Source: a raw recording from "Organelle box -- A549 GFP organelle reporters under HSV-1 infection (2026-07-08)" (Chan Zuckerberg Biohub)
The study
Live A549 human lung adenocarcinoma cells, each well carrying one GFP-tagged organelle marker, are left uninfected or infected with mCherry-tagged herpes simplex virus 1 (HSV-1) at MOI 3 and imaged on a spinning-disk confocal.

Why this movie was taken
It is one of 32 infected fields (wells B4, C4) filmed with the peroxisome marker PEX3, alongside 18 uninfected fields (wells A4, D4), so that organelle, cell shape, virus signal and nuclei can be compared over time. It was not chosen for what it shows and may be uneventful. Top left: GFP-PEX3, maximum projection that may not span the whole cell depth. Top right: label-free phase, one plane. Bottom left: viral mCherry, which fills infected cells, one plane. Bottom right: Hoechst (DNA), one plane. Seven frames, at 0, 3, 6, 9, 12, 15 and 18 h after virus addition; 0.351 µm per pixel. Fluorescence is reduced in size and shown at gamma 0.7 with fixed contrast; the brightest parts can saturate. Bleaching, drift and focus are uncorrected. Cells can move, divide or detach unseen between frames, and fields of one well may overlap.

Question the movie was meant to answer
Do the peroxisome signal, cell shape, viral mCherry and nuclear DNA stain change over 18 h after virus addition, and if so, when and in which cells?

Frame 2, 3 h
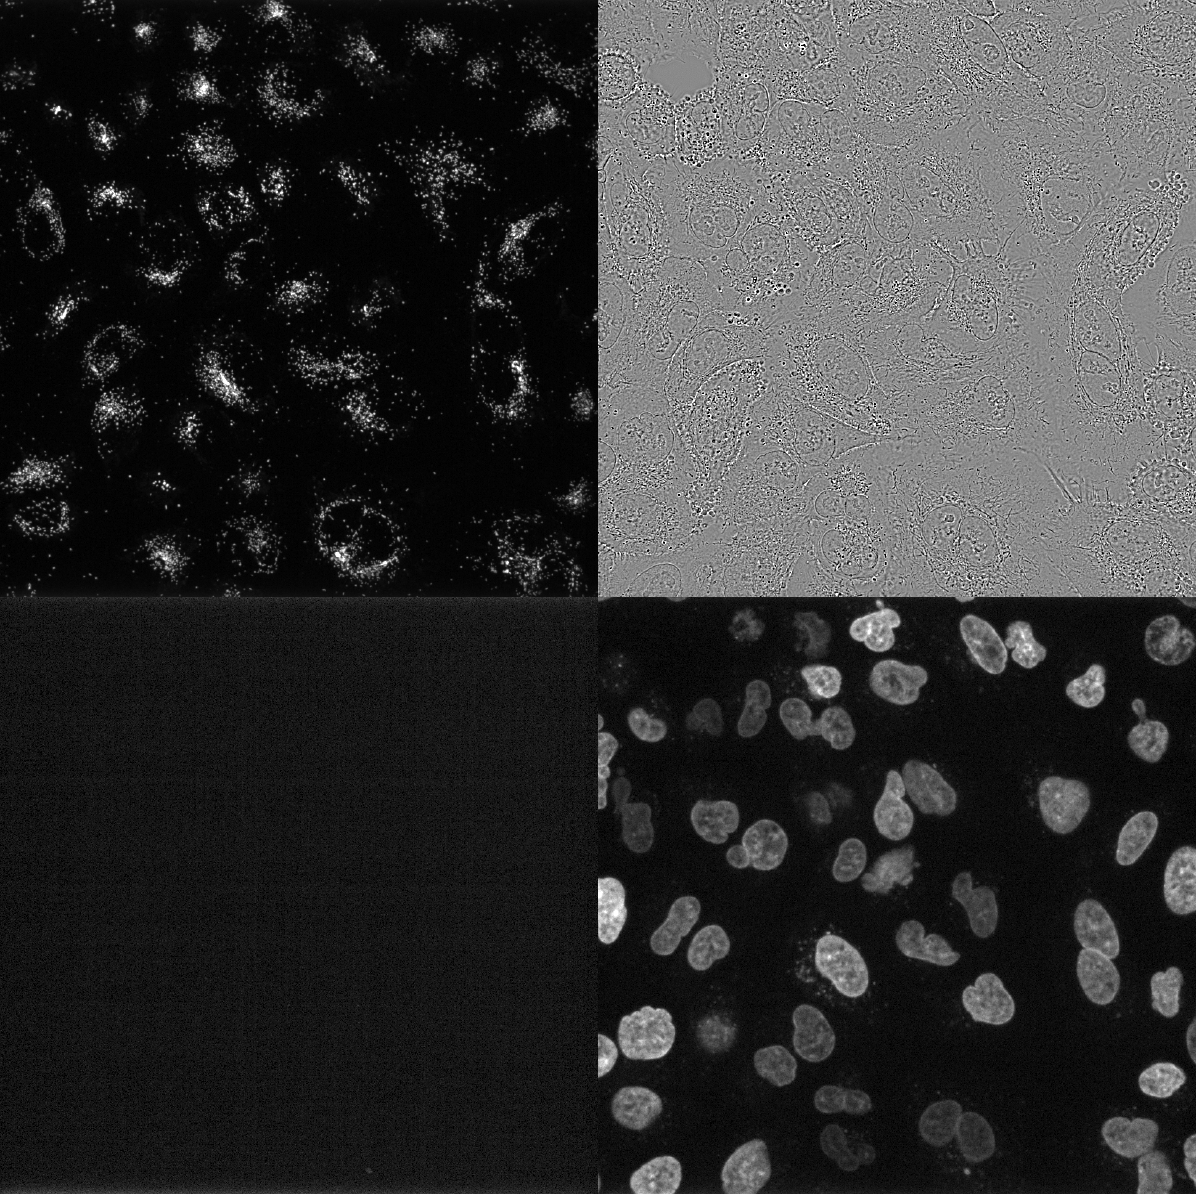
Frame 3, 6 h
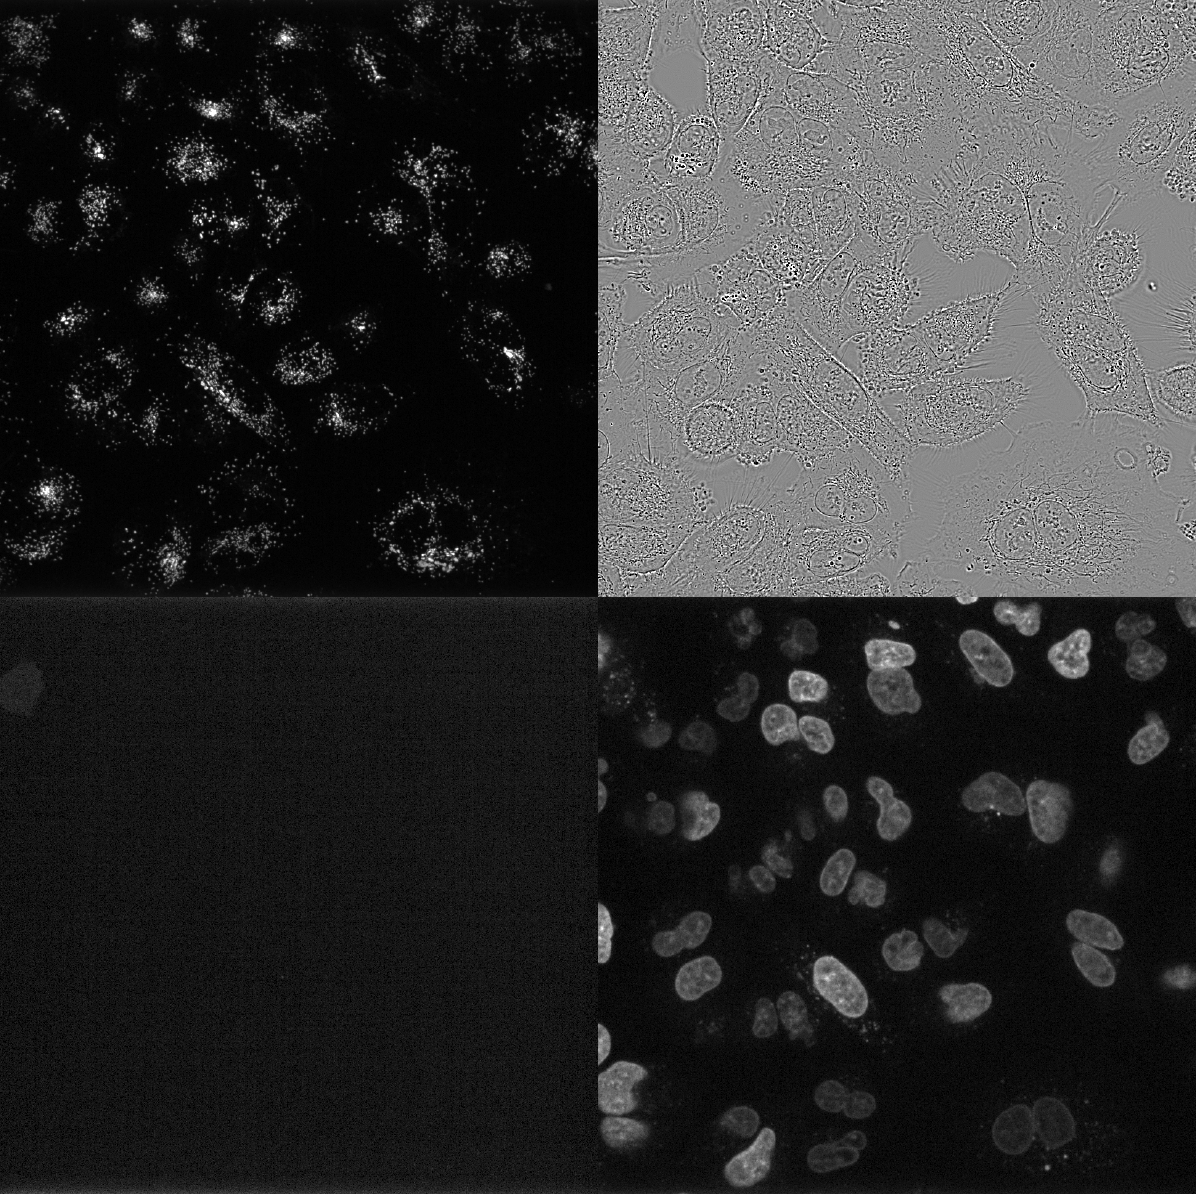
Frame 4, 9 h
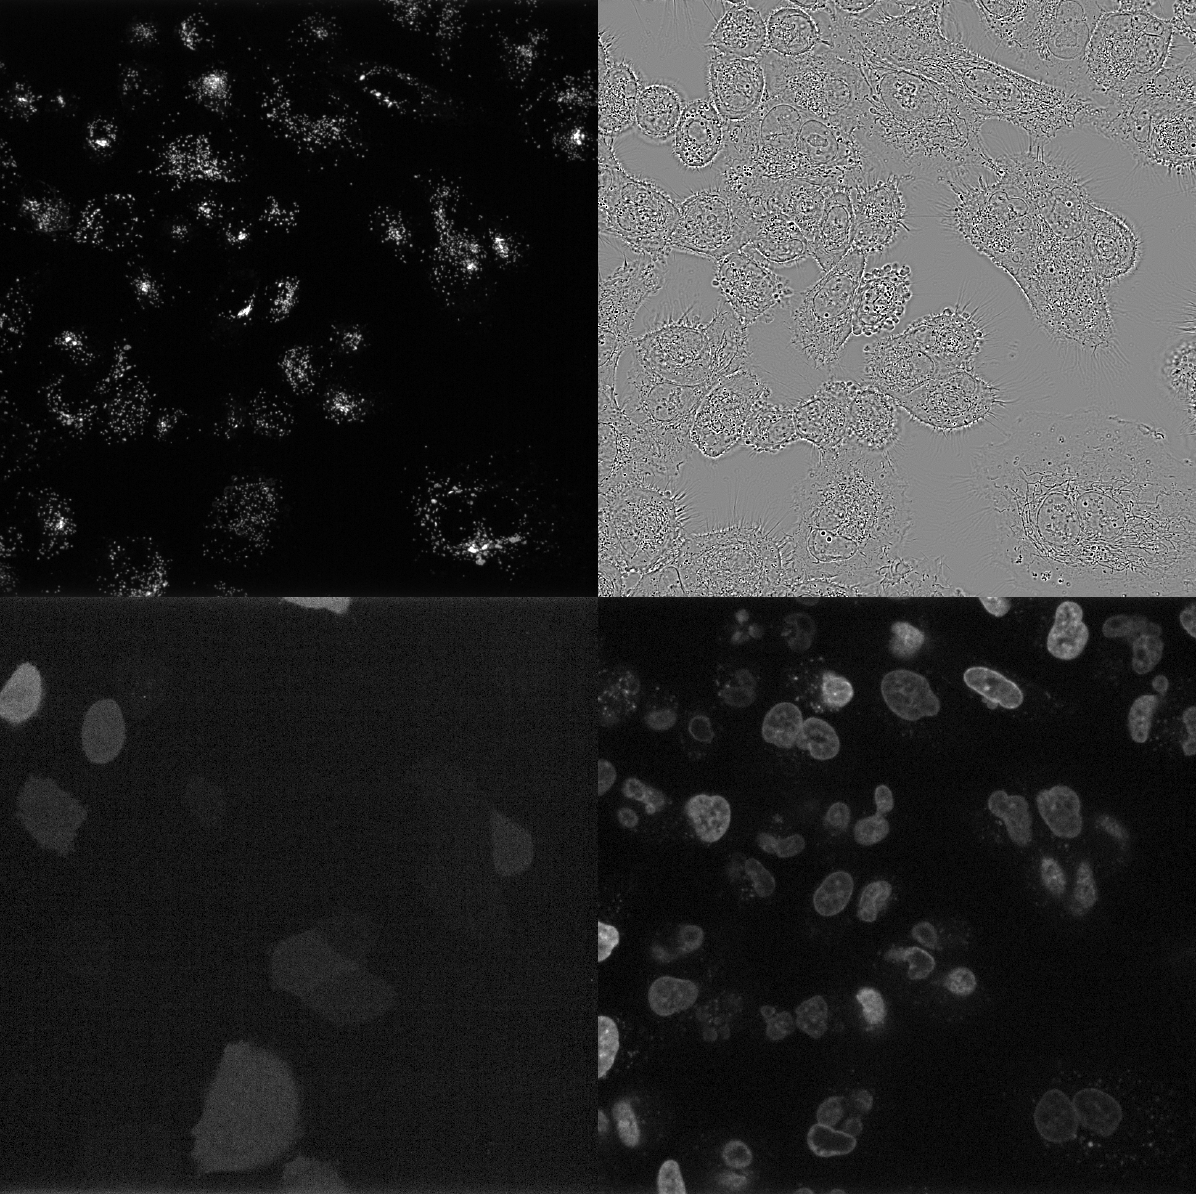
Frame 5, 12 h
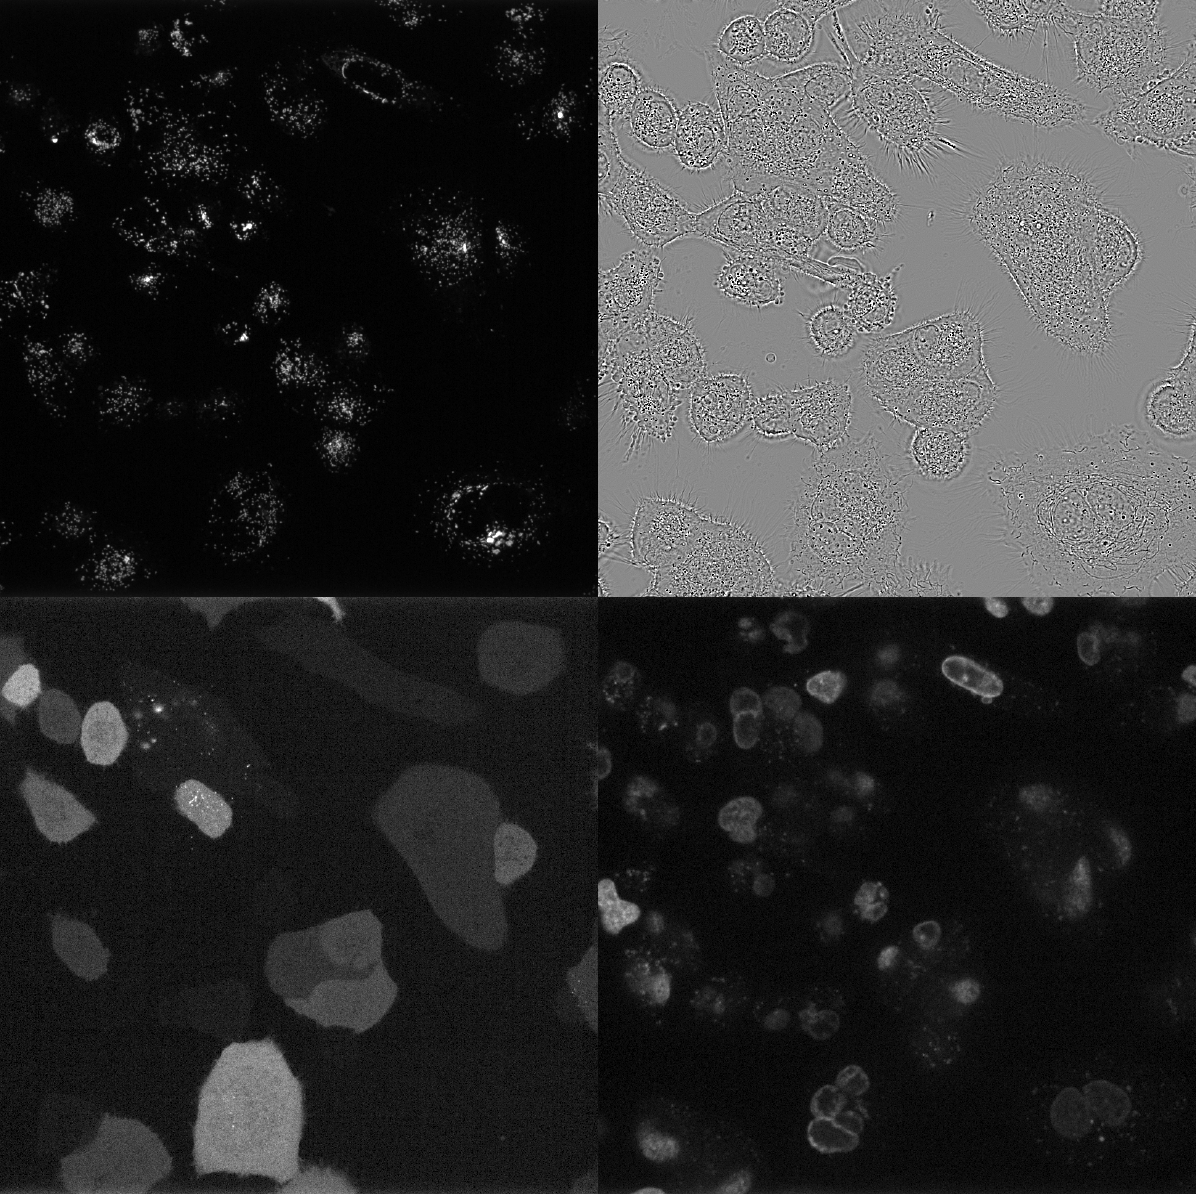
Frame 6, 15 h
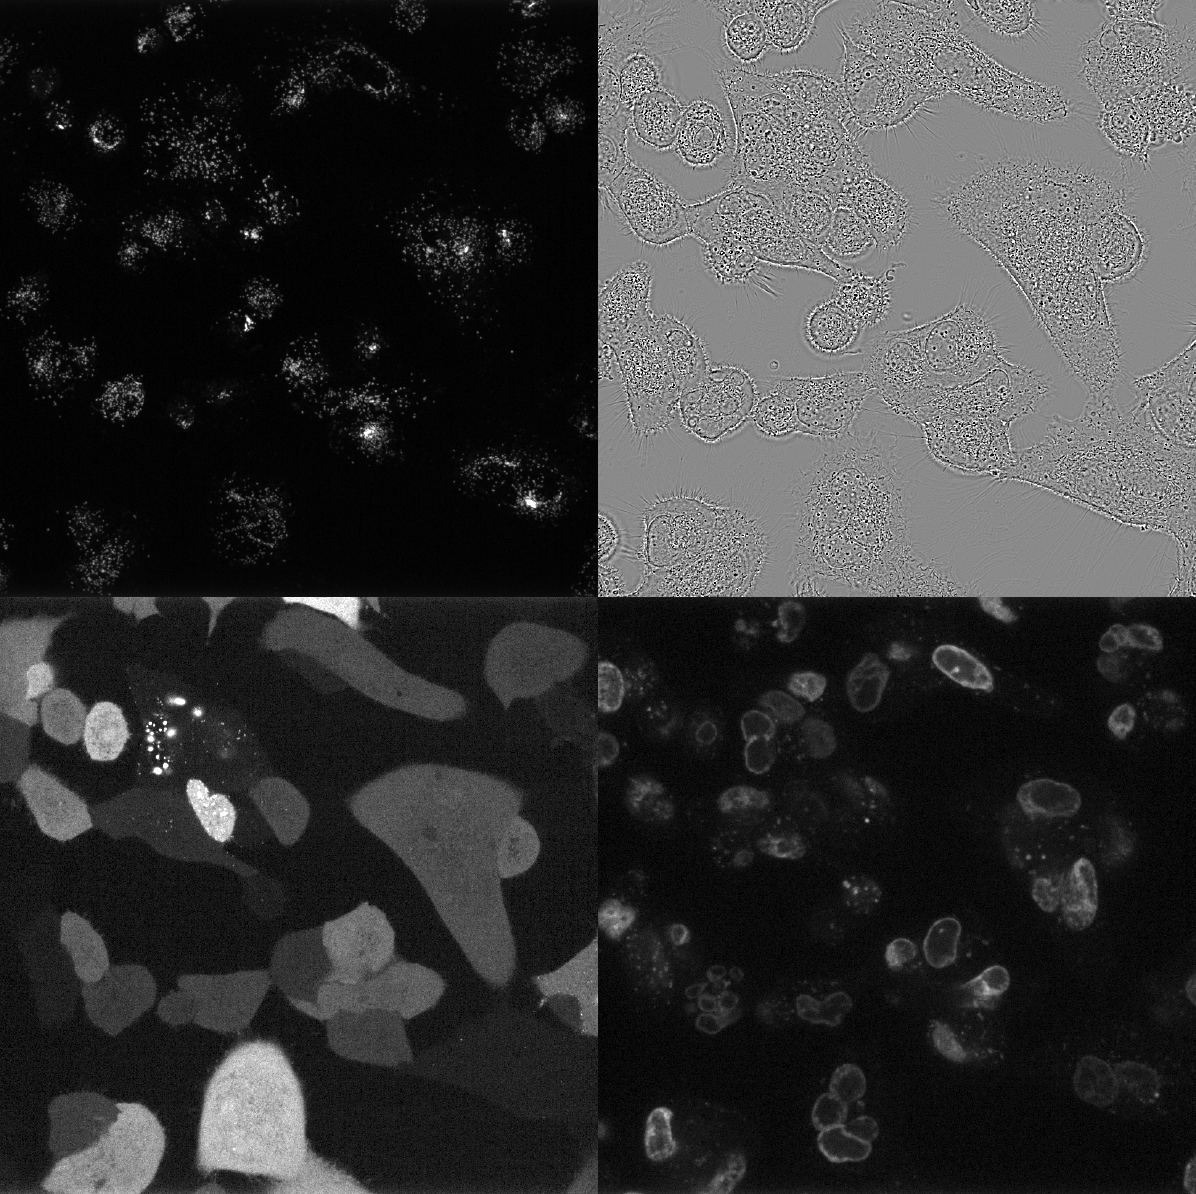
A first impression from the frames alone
Chromatin moves to the nuclear rim before viral mCherry is detectable. Seen: the elongated cell has a sharp Hoechst rim at 9 h while mCherry is at background, and is faintly positive at 12 h. The giant's nuclei look dim with a relatively bright rim from 6 h, but it is reporter-negative until 15 h. Known: replication compartments displace host chromatin to the rim. Inference: nuclear takeover can run ahead of the reporter by one or more 3 h intervals, so reporter onset would misjudge when a cell became infected. Alternatives are low reporter output per genome, dilution in a large cell, or rims that predate infection. The giant is the weaker case because its nuclei were already dim at the start.

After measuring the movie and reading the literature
DNA rim before viral marker: hint in few nuclei
A few nuclei, including one elongated cell, show DNA concentrated at the nuclear edge in the last picture before the virus's red marker can be measured, but uninfected nuclei can score as high and the other named cell had its rims from the start, so a general lead is not shown.

The decisive tests cannot be run here: a viral protein stain in rimmed, reporter-negative nuclei, Hoechst z-stacks and finer time steps. What follows concerns order in time, not cause.

HSV-1 replication compartments push host chromatin to the nuclear edge. The first reader proposed that this runs ahead of mCherry by one or more 3 h intervals, in an elongated cell and a binucleate giant.

The reporter half holds. Against background from the same image rows, the elongated cell's mCherry is 0.17 grey levels at 9 h (null maximum 0.08, so perhaps a trace), 10.8 at 12 h and 46 at 15 h. The giant is near background until 12 h and clearly positive at 15 h.

The nuclear half is mixed. The elongated nucleus looks sharp-rimmed at 9 h. Its score is 1.69, but was 1.63 at 3 h, and uninfected nuclei at 9 h reach 1.72. It leaves the control range at 12 h (2.14) and peaks at 15 h (2.94), with the reporter. A radial profile rises steadily from 6 h (1.47, 1.79, 2.08, 2.52), so an early shift is possible, though the nuclear outline also shrank 18% in a single plane. The giant fails: its two nuclei score 1.47 and 1.73 at time 0, with no sustained growth.

Across four infected fields the evidence disagrees. At 9 h, high scores are as common in reporter-negative nuclei (10/92) as in controls (5/59, p=0.78). But in the last negative frame before reporter onset, 5 of 28 linked nuclei score high, against 10 of 259 that stay negative (p=0.009) and 14 of 214 uninfected links (p=0.053). Without the elongated nucleus these become 0.033 and 0.13. The medians do not differ, and the cutoff was chosen after looking. This is a hint of a lead in a minority, not proof. I cannot claim the reverse order either: many nuclei are out of focus in the frame after onset.

C4_7, the same well, gives the best extra cases: a nucleus near (245,30), multi-chambered at 9 h with a 1.4-2.1 grey trace, and one at (413,197), scoring 1.75 at 6 h with 0.6 grey and 3.12 at 9 h with 18.6. B4_13 gave none.

Hoechst and mCherry are single planes, so projection is not the cause; focus, display gamma, downsizing and 3 h sampling could make or hide a slight rim or a weak reporter.

The record has no paper and gives no kinetic class for the reporter. The nearest paper opened, PMC6832731, shows margination concurrent with replication-compartment growth; PMC5671993 shows reporter onset varying by more than 3 h. What remains new is only the order relative to this reporter, and that is unsettled.

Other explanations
1. Margination really precedes measurable mCherry by up to one interval in a minority of cells: about 30%. For: 5/28 pre-onset nuclei with score >1.5 against 10/259 staying negative; C4_7 (413,197) scores 1.75 at 6 h with mCherry 0.6 +/- 0.6, then 3.12 with 18.6 at 9 h; C4_7 nucleus near (245,30) plainly multi-chambered at 9 h with only 1.4-2.1 grey; C4_7 (538,110) hollow at 0.8-0.9. Against: borderline versus uninfected links (p=0.053), weaker without the cell that prompted the test (0.13), median unchanged, pre-onset steps of +0.28 or more in 2/22 against 12/214 (p=0.63), threshold chosen after seeing data, nuclei within a field not independent.
2. Lead of more than one interval (the giant): about 3%; rims predate infection effects.
3. Detection threshold: contributes. Nuclei called negative by eye in C4_7 and B4_15 carry 1.4-2.2 grey; it does not explain the elongated cell (0.17).
4. Focus, shrinkage or a pre-existing rim: can account for the elongated cell at 9 h, not for its 12-15 h hollowing.
5. Low reporter output or dilution in the giant: not separable from late infection.

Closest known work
Nearest: PMC6832731 (opened): live EYFP-ICP4 HSV-1 with Hoechst in Vero and H2B in B cells. Margination is concurrent with replication-compartment growth, after about 4 h in Vero and 7.5 h in B cells; chromatin is highest near the envelope in uninfected cells too. Same: margination timed live beside a viral fluorophore. Differs: immediate-early protein fusion, 5-10 min intervals, other cells. Left as new: only whether margination can precede this particular cell-filling mCherry in A549 cells, which is unproven here.
PMC5671993 (opened): mCherry HSV-1 with Hoechst; reporter onset varies by more than 3 h between cells at MOI 5. Differs: CMV-driven nuclear mCherry, no rim measure in the passages read.
PMC7948757 (opened): ICP0/gC dual reporter as a single-cell timestamp, so the reporter's kinetic class sets the apparent stage. Differs: fibroblasts, no rim-versus-reporter timing in the passages read.
PMC5378911, PMC5473834, PMC8673650 (not opened): margination in HSV-1 infection. PMC6570482, PMC10374626 (not opened): single-cell heterogeneity.

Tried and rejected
My first version said the reporter 'usually' becomes visible with or before the strong rim, from 13 links in which 1 scored high before and 5 after. Relinking with a wider radius and mutual nearest neighbours (which now includes the elongated nucleus) gave 28 links, 5 high before and 6 after, so I withdrew that statement. First rim metric was confounded by touching and dim nuclei; replaced by the sector metric, which finds obvious hollow nuclei (21 of 48 positives >1.7 at 15 h against 1 of 76 controls) but misses lobed, multi-chambered and out-of-focus ones, including C4_7 (245,30) at 9 h and several visible in a check. Ring background for mCherry rejected at 9 h. The 3 h profile in a check merged two nuclei and was discarded. Link montage was viewed but some links may join different nuclei. Searches for a Hoechst change preceding a reporter found no direct report.

